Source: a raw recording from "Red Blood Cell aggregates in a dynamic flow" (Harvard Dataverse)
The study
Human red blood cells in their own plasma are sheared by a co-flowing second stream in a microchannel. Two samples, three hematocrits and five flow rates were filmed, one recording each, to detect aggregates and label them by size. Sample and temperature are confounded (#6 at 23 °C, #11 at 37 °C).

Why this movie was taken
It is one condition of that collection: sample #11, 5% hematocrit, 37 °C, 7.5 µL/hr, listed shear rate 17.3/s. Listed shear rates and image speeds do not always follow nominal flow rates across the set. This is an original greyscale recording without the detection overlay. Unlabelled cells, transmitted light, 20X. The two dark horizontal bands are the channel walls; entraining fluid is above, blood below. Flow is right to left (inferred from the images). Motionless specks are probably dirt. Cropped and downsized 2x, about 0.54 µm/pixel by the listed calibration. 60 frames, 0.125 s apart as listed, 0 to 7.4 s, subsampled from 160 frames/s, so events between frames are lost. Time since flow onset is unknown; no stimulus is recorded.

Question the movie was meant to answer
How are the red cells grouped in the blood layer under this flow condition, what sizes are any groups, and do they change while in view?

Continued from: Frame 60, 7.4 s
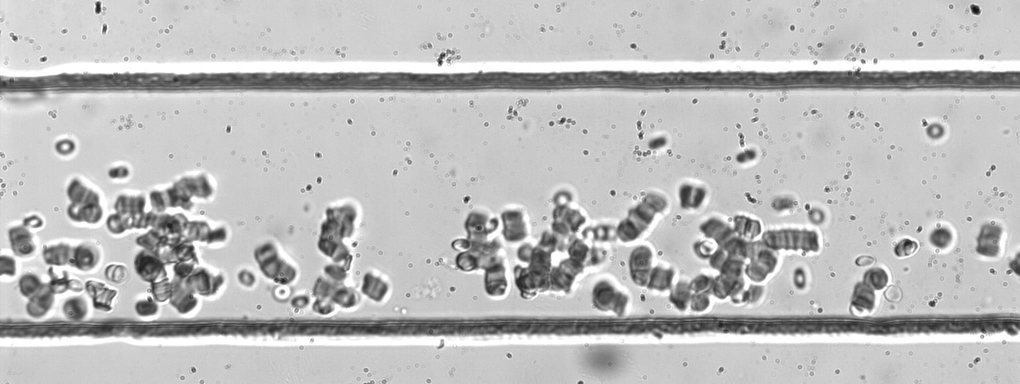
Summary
Human red cells in plasma adhere face to face into rouleaux, which join more loosely into branched clusters. In other work, plasma proteins such as fibrinogen drive this reversible adhesion. Here the entraining stream both brings groups together and pulls them apart, and it is not steady: cells high in the channel speed up about threefold by 3–4 s, slow to roughly half that by 5.6 s, stay slow to about 6.9 s, then begin to quicken. Single cells, rouleaux and a roughly 65 µm cluster were present at 0.0 s. Clusters split between stacks by 1.0 s as the flow accelerated, and again at 1.6–1.9 s while its speed was level. Groups closed into an apparent 140 µm chain at 3.0–3.3 s, near peak flow, which parted by 3.5 s. From 4.1 s clumps also travelled higher in the entraining stream. A dense aggregate rolled, stretched at a hinge and split by 5.5–5.6 s in the slow phase; its front half met other stacks, then rolled, unfolded and lost its rear by 6.9 s. At 7.4 s, stacks were still meeting and separating. Most rouleaux stayed banded while bending and tumbling.

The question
Partly answered. The movie clearly shows mixed grouping: single cells, pairs, rouleaux up to at least five discs, and branched clusters commonly tens of micrometres across (0.0, 3.9, 7.4 s). Apparent masses briefly reached about 100–140 µm (3.3, 4.6, 6.6 s). Groups do change in view: splitting is clearest at 1.6–1.9, 5.4–5.6 and 6.6–6.9 s. Joining is less certain, because cells overlapping at different depths can mimic contact, and tumbling alters apparent size; related work in the same kind of channel, 60 µm deep, reports the same overlap problem [PMC6053157]. Apparent groups are larger late, when flow is slower, but more cell area is also in view and different groups pass through, so this does not demonstrate growth. In two sister recordings, at 5 and 10 µL/hr, the flow also drifted severalfold and group size did not consistently fall with speed. Exact cell counts, a steady-state size distribution and effects of shear, hematocrit or temperature cannot be obtained from this single recording.

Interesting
1. Clusters usually part between rouleaux, while discs remain stacked. Small inter-rouleau contacts may be the weakest links. Confidence is moderate, since some contacts may be overlap, and in plasma doublets the force needed for separation can rise as contact area shrinks, perhaps because fibrinogen cross-bridges crowd into it [PMC9763627]. Depth-resolved imaging at stepped shear, with fibrinogen varied, could compare the strength of both junctions.

2. The drive varies severalfold within one 7.4 s recording, so one listed shear rate does not describe it. The change is certain; uneven pumping is a likely but untested cause, and unsteady flow is common in slow syringe-pump systems [PMC7231304]. Logging pressure or tracking beads while imaging would show whether breakup follows acceleration, although a large aggregate also split here while flow was slow.

3. Sharpness reports speed: at equal height, sharper cells and stacks tend to outrun blurred ones, and one pale, thin-rimmed cell at 3.3–3.6 s moved at about 690 µm/s, 2.6 times as fast as a dark clump beside it. Sharp cells probably lie near a focal plane in faster, deeper fluid, and many dark aggregates near the floor or roof, so typical in-plane speeds understate the shear and do not contradict 17.3/s. The link is clear; the depths are inferred. It also makes focus a simpler explanation than lysis for pale cells, though ghosts are not excluded. Focus-stepped imaging with beads, plus hemoglobin absorption near 415 nm, would test both.

